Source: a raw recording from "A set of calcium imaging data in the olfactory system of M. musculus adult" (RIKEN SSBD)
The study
The authors use in vivo two-photon GCaMP imaging in adult mice at several levels of the olfactory system (sensory neuron cell bodies, their axon terminals in glomeruli, mitral/tufted cells), comparing activity during nasal airflow and during odors at several dilutions.

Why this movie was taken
It is one recording of a series pairing continuous with periodic (sniff-like) airflow; this is the continuous one, with benzaldehyde 1:1000. Cell type (mitral/tufted, probably dendrites in glomeruli), odor, dilution and airflow are inferred from labels. GCaMP (variant not recorded) brightens as calcium rises. Both panels show the same 509 x 24 µm strip, 0.66 µm per pixel. Top: fluorescence in gray, fixed contrast, lightly smoothed. Bottom: dF/F against the 41-46 s mean, blurred: black no change, red +30%, yellow +80%, white +150% or more, blue -25%, cyan -50%. 188 frames, 0.106 s apart, each the mean of 3 scans, cover 41.0-60.8 s of a 315 s recording. Stimulus times are not recorded; the first of six presentations is estimated at about 48 s from other sampled trials, and the odor may be pulsed. No motion or bleaching correction, so shifts can mimic signal changes.

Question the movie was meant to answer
Does calcium in this strip change around the presumed odor presentation under continuous airflow, and if so where, when and in which direction?

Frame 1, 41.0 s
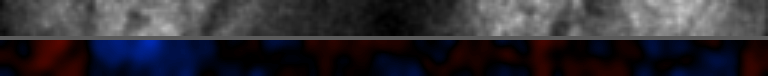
The strip probably crosses several olfactory bulb glomeruli, where mitral and tufted cells spread their GCaMP-filled apical dendritic tufts. The brighter patches are roughly 50-100 µm wide, the size of mouse glomeruli. The dim stretch between them holds little labelled dendrite, and the small dark spots within them could be unlabelled juxtaglomerular cells or vessels.

In each glomerulus, axons of sensory neurons expressing one odorant receptor release glutamate onto these tufts. Depolarization and dendritic spikes then admit calcium, while periglomerular and short-axon cells hold the output in check. Mitral and tufted cells can therefore be excited or suppressed by an odor. From other work, sensory neurons also respond to the pressure of airflow [PMC8007577], so continuous flow may itself supply background drive. The experiment asks what benzaldehyde adds to, or removes from, that activity.

The odor is presumably still about 7 s away, and the tissue is near its resting level but not uniform. One bright glomerulus averages about 8% below its own 41-46 s mean, while its dim neighbour at the end of the strip is about 4% above. That small patch-by-patch difference could be ongoing, glomerulus-specific calcium fluctuation, although a single frame cannot exclude uncorrected tissue movement. Elsewhere the deviations are small and scattered, as expected from noise.

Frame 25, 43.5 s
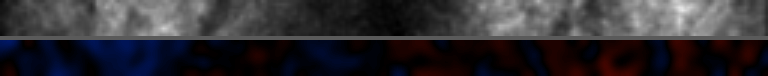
The glomeruli are fluctuating around rest, with no lasting shift in calcium before the presumed odor. The bright glomerulus that began low had risen about 8% above its mean by 41.8 s and reached about 15% at 42.5 s, then fell back and is again slightly low. The large bright glomerulus at the other end dipped about 8%, swung to about 11% above its mean within half a second, and was slightly below it again by 42.3 s. The patch beside it did not follow.

These swings fill whole glomeruli and largely respect their borders, which supports the reading of glomerulus-specific activity. Mitral and tufted cells sharing a glomerulus receive common sensory input and are coupled there, so brief shared bursts are plausible, perhaps driven by airflow. At 42.5 s the dim end glomerulus and the patch beside the large one rose about 11% with the first, so some input may be shared. The dark spots stay in place, which argues against large sideways movement, but small focal shifts remain possible. An odor response will have to outlast or exceed this background.

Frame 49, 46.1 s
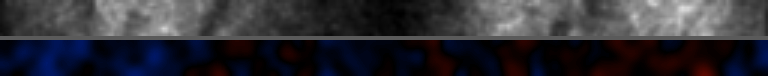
The glomeruli are still at rest: calcium wanders up and down, and no tuft holds a new level. The patch beside the large bright glomerulus dipped about 8% below its mean near 44.1 s and was about 6% above it 0.3 s later. The dim end glomerulus pulsed to about 14% at 44.2 s; it and its bright neighbour are now about 5% low. Because the 41-46 s mean is the reference, ups and downs here should nearly cancel, so these lows are not evidence of suppression.

Opposite sides of each bright tuft rise and fall together, while different glomeruli are at most loosely related, so these swings are coordinated within a glomerulus rather than mainly detector noise. Activity also differs between glomeruli: four of them wander by about 5%, whereas the mid-strip tufts and the narrow patch beside the large glomerulus stay within a few percent. Their mitral and tufted cells may have little ongoing drive. The active tufts probably follow spontaneous or airflow-driven sensory input, with small focal shifts still possible. Steady airflow has produced no sustained trend, leaving a fluctuating but level baseline before the presumed odor.

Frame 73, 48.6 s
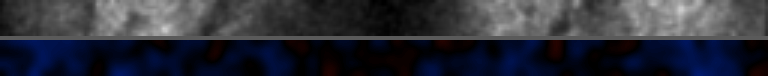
The glomeruli are still fluctuating around rest, and none shows a sustained odor response although the estimated onset of about 48 s has passed. The dim glomerulus at one end of the strip brightened by about 14% at 46.4 s and 9% at 48.2 s, and each time it was back near or below its mean about 0.4 s later. Its bright neighbour was slightly low during both pulses, with a brief high of about 13% at 46.8 s between them. The two swing in opposite directions here, but not consistently since the movie began, so separate inputs explain this better than a fixed antagonism.

No regular rhythm appears. In a paired recording of this same strip under periodic airflow, these tufts swing about once per 0.6 s, in step with the artificial sniffs. Their sensory input is therefore probably airflow-sensitive, and steady flow seems to remove the pacing without silencing them.

By 48.6 s calcium is about 3-5% below the mean across several glomeruli. Early odor-evoked inhibition could look like this, but so could a chance overlap of lows or a slight focal shift, and the dip is no deeper than earlier ones.

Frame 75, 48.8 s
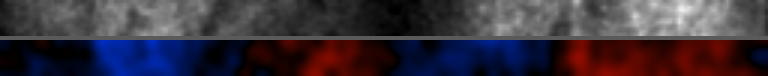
The glomeruli have moved apart: within about 0.2 s some gained calcium while one lost it, the pattern expected if an odor excites some tufts and suppresses others. At 48.8 s the large bright glomerulus at one end is about 10% above its mean, after being about 5% below it at 48.7 s. The narrow patch beside it reaches about 14% and a dimmer mid-strip region about 9%, both well outside their own quiet resting range. The bright glomerulus toward the opposite end instead falls to about 10% low at 48.7 s and 13% at 48.8 s, slightly deeper than any resting dip, and another patch stays modestly low.

Benzaldehyde could be driving sensory axons in the rising glomeruli. The falling glomerulus was already low one step before any tuft was visibly excited, so inhibition from the excited tufts seen here cannot easily account for its start; loss of its own sensory input, or inhibition from outside the strip, could. The timing fits the estimated onset, but persistence must decide. The rising glomerulus has left the shared dip at 48.6 s, so that dip was not the start of strip-wide inhibition. The dark spots barely move, though a focal shift could still contribute.

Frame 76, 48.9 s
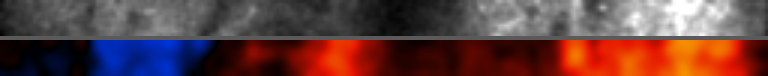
The tufts in the large bright glomerulus and the narrow patch beside it are now strongly excited. Their calcium climbs from about 10-15% to 40-45% above the mean in a tenth of a second, far beyond the 10-15% swings seen at rest. The dendrites brighten in the fluorescence itself while the dark spots between them hold position, so tissue shift is an unlikely cause. The rise stops sharply at one edge, as expected if a glomerulus's mitral and tufted cells share sensory input. The dimmer mid-strip region climbs too, to about 28%.

The bright glomerulus toward the opposite end deepens to about 16% low, beyond its resting dips, and has fallen step by step since 48.7 s. Its tufts are therefore probably suppressed as benzaldehyde begins driving the others. Lost airflow drive or inhibition could do this. In other work, calcium suppression in these tufts nearly always came with reduced glutamate input, with little evidence for lateral inhibition as the source [PMC8059884].

The modestly low patch beside the narrow one is now about 9% above its mean, so its low was probably fluctuation.

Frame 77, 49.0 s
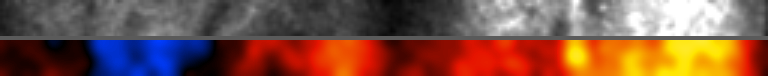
The odor-like excitation is deepening and spreading to more glomeruli. Calcium in the large bright glomerulus at one end climbs again, from about 43% to 70% above its mean. The tufts just across its sharp edge, only about 9% up at 48.9 s, jump to about 28%. Fluorescence rises there too, with its fine structure in place, so this is more likely calcium than movement. The edge I took as a limit of shared input therefore marked, at least partly, a difference in timing.

This later patch probably receives axons from receptors less sensitive to benzaldehyde, which take longer to drive its mitral and tufted cells; its rise is already more than twice its resting swings. The mid-strip region reaches about 38%, and excitation extends into the tissue beside it. The weak rise in the dim stretch, about 12%, could be scattered light.

The low glomerulus deepens to about 18% below its mean and has now fallen for several frames in a row. No resting dip lasted this long or went this deep, which makes real suppression likely.

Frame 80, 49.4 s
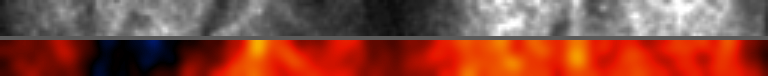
The first-excited glomerulus is already coming down while other tufts are still active, so the odor-like response passes through the strip in sequence. Calcium in the large bright glomerulus peaks near 80% above its mean at 49.2 s, then falls to about 33% by 49.4 s. The tufts across its sharp edge reach about 43% and stay there, well beyond resting swings, which supports a later response. The mid-strip region declines from about 41% to 23%, while a slanting, process-like structure beside it brightens to about 55-60% at 49.3 s.

So fast a fall suggests that drive to those tufts has dropped, perhaps through feedback from periglomerular cells or a gap between odor pulses; a small focal shift could exaggerate it.

The low glomerulus climbs back to its mean by 49.4 s. Its calcium had stayed well below that mean for about 0.6 s, longer and deeper than any resting dip, so this was probably a brief real suppression. The dim end glomerulus beyond it jumps to about 28% at 49.3 s and falls to 15%. That is twice its largest resting pulse, so its tufts have probably joined the odor response.

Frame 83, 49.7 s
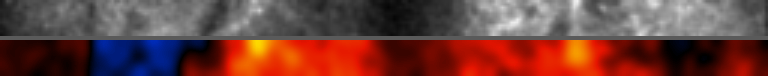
The odor-like response is now splitting by time course, with one glomerulus shutting off while other dendrites stay excited. Calcium in the first-excited glomerulus falls from about 23% above its mean to 8% by 49.7 s, parts of it to baseline, and its fluorescence dims with the fine structure in place. The tufts across its edge decline more slowly, to about 26%, yet the narrow patch between the two recovers slightly, to nearly 50%. The slanting structure mid-strip reaches about 75% at its brightest, with its neighbouring tissue at about 30%.

The low glomerulus drops again, to about 10% below its mean, but not across its full width: the side facing the mid-strip tufts stays about 6% above. Such a fall implies ongoing resting activity, perhaps airflow-driven, that the odor period is removing.

This second dip coincides with a small second rise in the narrow patch and the mid-strip region, about 0.5 s after the first peak. Sensory input may therefore arrive in two pulses, from odor pulsing or residual modulation of nasal flow. The brief responder loses its drive between them, perhaps with help from feedback inhibition.

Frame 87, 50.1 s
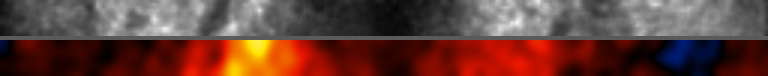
Excitation is narrowing onto one set of dendrites, while the suppressed glomerulus is released. Most of the low glomerulus stays about 6-7% below its mean through 49.9 s, then rises in a single 0.1 s step to about 8% above, and remains there; the side facing the mid-strip tufts was already raised and jumps further, to about 26%. Its fluorescence brightens around a dark spot that barely moves. Tufts regaining calcium this quickly suggest renewed firing, probably as inhibition lifts or airflow-driven input returns. Calcium came back toward the mean between the two dips, so suppression was intermittent rather than a sustained block.

The slanting structure climbs further, to about 100% at its brightest at 49.9-50.0 s, and is only slightly lower at 50.1 s, whereas the dim tissue beside it falls to about 13%. That contrast suggests locally maintained drive rather than lingering GCaMP signal alone. The narrow patch between the other two glomeruli also fades, from about 40% to 12%, so its persistence was temporary.

The first-excited glomerulus is back at its mean, with one part up to 10% low, possibly the start of after-inhibition but within resting range.

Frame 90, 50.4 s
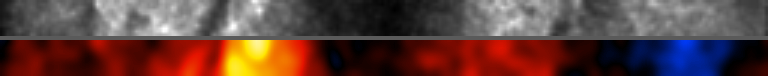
The first-excited glomerulus is swinging from excitation into undershoot, while a glomerulus mid-strip stays strongly driven. The first responder deepens step by step from about 3% to 10% below its mean, and 14% in its core, while its fluorescence dims without an obvious shift in texture. Slow sensor decay alone would not carry calcium below rest, so its mitral and tufted cells have probably lost part of their ongoing activity, through after-inhibition from periglomerular or granule cells or weakened sensory input. The steady decline after a large rise favours this over noise, and the core is already somewhat below its deepest resting dip.

The mid-strip dendrites average about 60% above their mean, with a focus near 110%, filling a block roughly 50 µm wide with sharp borders. That makes a small glomerulus likelier than the slanting process I described, and points to sustained benzaldehyde input. The tufts between these two ease to about 20%. The formerly low glomerulus reaches about 15%, the top of its resting range, and nearly 30% on the side facing the mid-strip tufts, so the undershoot is local rather than strip-wide bleaching.

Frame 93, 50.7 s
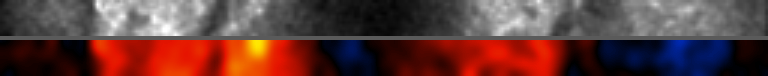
The glomerulus that was suppressed earlier is now being excited as the strongly driven one next to it weakens. Its calcium holds at about 17% above the mean, then jumps across its width to about 28-32% in the last 0.1 s. Its dendrites brighten in the fluorescence too, with dark spots in place and the rise stopping at its outer border, so calcium is likelier than movement. Its mitral and tufted cells may be rebounding from inhibition or receiving late benzaldehyde input. The size is about twice its largest resting swing, though it must persist to count as a response.

The mid-strip tufts meanwhile ease from about 53% to 39%, except for one focus near 80%. Falling sensory drive or feedback inhibition could explain this, and their decline could also release the neighbour, though timing alone cannot prove it.

The tufts beside the first responder climb again, from about 21% to 25-28%. The first responder itself stays about 6-9% low, and deeper in its core, so its undershoot is outlasting the earlier brief dips.

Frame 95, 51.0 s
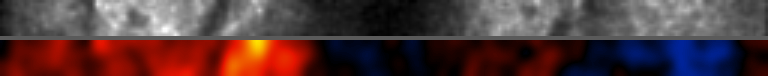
The tufts beside the first responder are losing their excitation, while the formerly suppressed glomerulus and the small mid-strip one stay raised. The tufts beside the first responder fall from about 25% above the mean to 13% in 0.1 s and 7% by 51.0 s, back within their resting range. Their fluorescence dims around a dark spot that stays put, so their mitral and tufted cells are probably returning toward resting activity.

The formerly suppressed glomerulus eases only to about 20% and holds there, still above any resting burst. Its excitation has followed directly from its suppression, so rebound or late odor input remains the better reading. Because the two separated glomeruli now diverge, a focal shift common to the strip is unlikely to explain both.

The mid-strip tufts average a little under 40%, with their focus near 75%, so they are weakening but still well driven. The first responder stays about 8% low, and 11% in its core, extending its undershoot.

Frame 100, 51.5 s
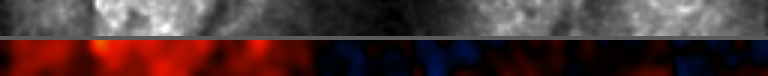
The odor-like response is winding down from both sides, as the last strongly driven glomerulus loses excitation and the first responder comes out of its undershoot. The small mid-strip tufts decline step by step, their focus falling from about 75% above the mean to 30% and their average from 37% to about 14%, still above their very quiet rest. Sensory drive has probably faded or adapted, leaving GCaMP signal to decay.

The first responder climbs from about 8% below its mean to baseline by 51.5 s, regaining fluorescence with its texture in place. Its low thus lasted over a second, longer than resting dips, and reversed, so after-inhibition or a temporary loss of input fits better than bleaching.

The formerly suppressed glomerulus keeps fluctuating at about 15-25%, so its excitation outlasts any resting burst and fits late drive or rebound. A spot on its sharp edge is brighter, about 35% up, with no measurable sideways shift of the tissue, so it may be a more strongly active dendrite. The dim end glomerulus beyond that edge rises to about 16-19% from 51.3 s, slightly above its resting pulses.

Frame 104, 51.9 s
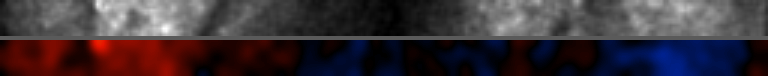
The odor-like excitation has mostly ended, but the formerly suppressed glomerulus keeps a modest calcium elevation. Its tufts fluctuate at about 20-30% above the mean until 51.8 s, then ease to about 15%. The dim glomerulus across its sharp edge meanwhile drops from about 16% to baseline and partly rebounds at 51.9 s, much like its resting pulses. Only one of the two stays elevated, which favours weak late drive or rebound over a fluctuation shared by both. The spot on that edge stays brighter than the rest without measurable sideways movement, so locally stronger dendritic activity is plausible.

The small mid-strip tufts fade from about 10% to 3%, consistent with lost sensory drive and clearing calcium.

The first responder hovers near baseline, then dims again to about 8% low across most of its width by 51.9 s. Its recovery at 51.5 s was therefore not lasting. Renewed inhibition is possible, but this dip is at the edge of the resting range. The tufts beside it rise to about 12% at 51.7 s and return to baseline, probably a background fluctuation.

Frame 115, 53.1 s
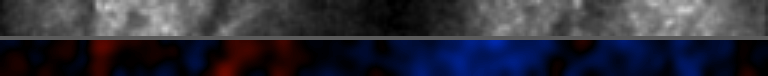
The formerly suppressed glomerulus is losing its late excitation, and most tufts are returning to the resting range. After holding about 22% above the mean at 52.0-52.1 s, its calcium falls across the whole tuft to about 7% by 52.6 s and near baseline at 53.1 s, while its dark spot holds position. This gradual decline after roughly two seconds fits fading late drive or rebound with GCaMP signal clearing, better than a resting burst. The spot on its sharp edge fades with it, from about 28% to 10%, as an active dendrite would.

The dim end glomerulus instead stays intermittently raised, at 8-14% from 52.6 to 53.0 s, before dropping to its mean. Its tufts may be receiving weak lingering drive.

The first responder deepens to about 13% low at 52.1 s, and 17% in its core, then recovers to only slightly below its mean. That dip exceeds its resting ones, so its undershoot has two phases with a brief recovery between them. The tufts beside it drop about 8% low at 52.3 s, recover by 52.6 s and are low again at 53.1 s, which resembles background activity.

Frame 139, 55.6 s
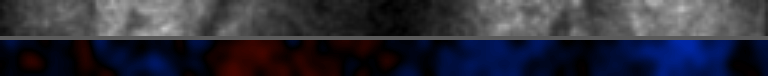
The dim end glomerulus stays slightly raised in repeated small pulses, while the other tufts fluctuate around or slightly below rest. Its tufts reach about 11% at 53.7 s, 15% at 53.9 s and 12% at 54.5 s, falling to a few percent between them, and are at their mean by 55.0-55.2 s. No single pulse exceeds its resting ones, but their average of about 8% is well above its level before the odor. Since its jump at 49.3 s it has remained modestly elevated for over five seconds, so its mitral and tufted cells may keep a weak late drive; a change in resting activity unrelated to odor is also possible. The bright neighbour joins only briefly, with about 12% at 53.7 s and 9% at 54.6 s.

The tufts beside the first responder fall about 11% low at 54.1-54.2 s and the first responder about 8% low at 54.4 s. Both return to baseline at 54.8 s and are low again, by 5-10%, at 55.2-55.6 s. Shared input or a focal shift could link them. Their recovery between dips argues against steady suppression or bleaching.

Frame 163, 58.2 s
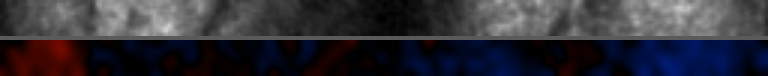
The glomeruli have settled back into separate resting-range fluctuations, with no renewed odor-like excitation. The first responder recovers from about 9% below its mean at 55.6 s to 9% above it at 56.6 s, then falls about 9% low by 57.7 s. On average it sits about 3-4% low, whereas the mid-strip tufts stay at their mean. Bleaching would dim them all, so a slight loss of this glomerulus's ongoing or airflow-driven activity is likelier, although a small focal shift could do the same.

The tufts beside it often swing the opposite way: about 6% high at 56.0 s, 8% low at 56.9 s and 8% high at 57.7 s. This weakens the shared input I suggested at 54.3-55.6 s. Lateral inhibition could alternate their activity, but independent bursts or small focal shifts could too.

The formerly suppressed glomerulus rises only about 4-5% at 56.5-56.9 s before dipping to about 10% low at 57.4 s. The dim end glomerulus, slightly raised with it, returns to baseline, then rises alone to about 8% at 58.2 s, resembling its resting pulses.

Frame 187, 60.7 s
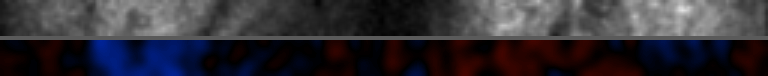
The glomeruli end the movie in the resting regime, each swinging around its mean with no new odor-like change. The formerly suppressed glomerulus falls to about 8% low at 58.6 s, is about 7% high at 59.4 s together with the small mid-strip tufts, then is low again at 59.8 s and about 10% low at 60.7 s. Its dark spot holds position and the swings fill the tuft, so bursts and pauses in its mitral and tufted cells are plausible, perhaps driven by airflow.

These late dips are shallower and shorter than its low near 49 s, which reached 18% and lasted about 0.6 s, so they do not undercut the reading of that low as suppression. The tufts beside the first responder drift between a few percent low and about 7% high at 60.3 s, while the first responder mostly remains slightly low.

The convincing changes are therefore the excitation from about 48.8 to 51.5 s, staggered across several glomeruli, the first responder's undershoot, and one glomerulus's suppression followed by excitation until about 52.5 s. Benzaldehyde probably drove them, but the unrecorded odor timing leaves that unproven.

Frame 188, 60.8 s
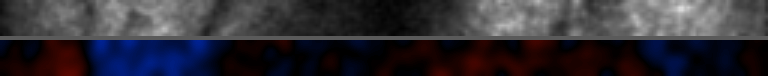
The glomeruli stay in the resting regime in this last 0.1 s step, and no new odor-like response begins. The formerly suppressed glomerulus remains about 10% below its mean across its width, with its dark spot in place. Next to it, the dim end glomerulus edges up to about 4% above its mean, most strongly near their sharp border. A rise this small, seen in one frame, is within its resting flicker and cannot be called a burst.

Such opposite deviations across that border also appeared at times before the presumed odor, but the two tufts have as often moved together, so they probably reflect separate ongoing input to each set of mitral and tufted dendrites rather than steady antagonism. The tufts beside the first responder and the first responder itself are close to their means. The movie therefore ends with the glomeruli fluctuating separately, which leaves the staggered excitation and the local decreases near 49-52 s as its convincing response.

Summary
In each glomerulus, sensory axons expressing one odorant receptor excite mitral and tufted dendrites, while local interneurons limit their output. GCaMP brightens as calcium enters those dendrites. From 41 to 48.6 s four glomeruli fluctuated around rest by up to 10-15%, each as a unit, while the others were nearly silent. At 48.8-48.9 s the large glomerulus was excited, peaking near 80% at 49.2 s and returning to baseline by 50.1 s. The narrow patch beside it, a mid-strip region and the tufts across its edge reached about 40-75%. A small mid-strip glomerulus began almost together with them but built up to an average of about 60%, with a focus above 100%, around 50-50.4 s, and faded by 51.9 s. The first responder then fell about 10% below its mean from 50.3 to 51.4 s and again near 52.1 s. The bright glomerulus toward the other end was up to 18% low from 48.7 to 49.3 s, dipped again until 49.9 s, then was raised by 20-30% until about 52.3 s. The dim end glomerulus jumped to 28% at 49.3 s and stayed slightly raised until about 55 s. Afterwards the tufts fluctuated within their resting range.

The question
Partly answered. Calcium clearly changes near the presumed onset, and in both directions. It rises in the large first responder, its neighbours and the mid-strip tufts (48.8-50 s), and for longer in the small mid-strip glomerulus (48.9-51.5 s); 48.9 and 50.4 s show the sequence. It falls in the other bright glomerulus: the low at 48.9 s is deeper and longer than those at 41.0 and 60.8 s, and later turns into excitation. The first responder's undershoot at 50.4 s is a smaller, later decrease. The dim stretch rises by about 17%, possibly as scattered light. A paired recording of the same strip under periodic airflow shows the same directions in the same tufts at nearly the same time, so these changes are probably locked to the odor. The responses there are mostly larger, but one trial each, unrecorded timing, possible odor pulsing and uncorrected focus leave the cause and airflow's contribution unproven.

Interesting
1. Excitation is staggered: the large glomerulus peaks about 0.8-1.3 s before the small one, although both start within about 0.1 s. The difference is thus mainly one of duration and build-up, which could reflect receptor sensitivity, odor pulses or local circuitry. I am confident of the order, which recurs in the periodic recording, less of its cause. Repeated, time-stamped presentations across dilutions, with sensory axons imaged alongside, would test it.

2. One glomerulus is suppressed first and excited later, and its fall is visible one step before any excitation in the strip. Loss of its own sensory input fits this better than inhibition from the tufts seen here. In other work, calcium suppression in these tufts nearly always came with reduced glutamate input [PMC8059884]. I am fairly sure the suppression is real but unsure of the mechanism; the first responder's undershoot raises the same question. Imaging glutamate and calcium together, blocking GABA receptors locally, or stopping airflow would separate the two.

3. The four glomeruli that fluctuate at rest here swing about once per 0.6 s under periodic airflow, while the others barely move in either recording. Continuous flow may therefore remove the pacing of an airflow-driven input without silencing it. Confidence is moderate, from one pair of recordings. Comparing motion-corrected traces with airflow on, off and periodic, with sensory axons imaged alongside, would test it.

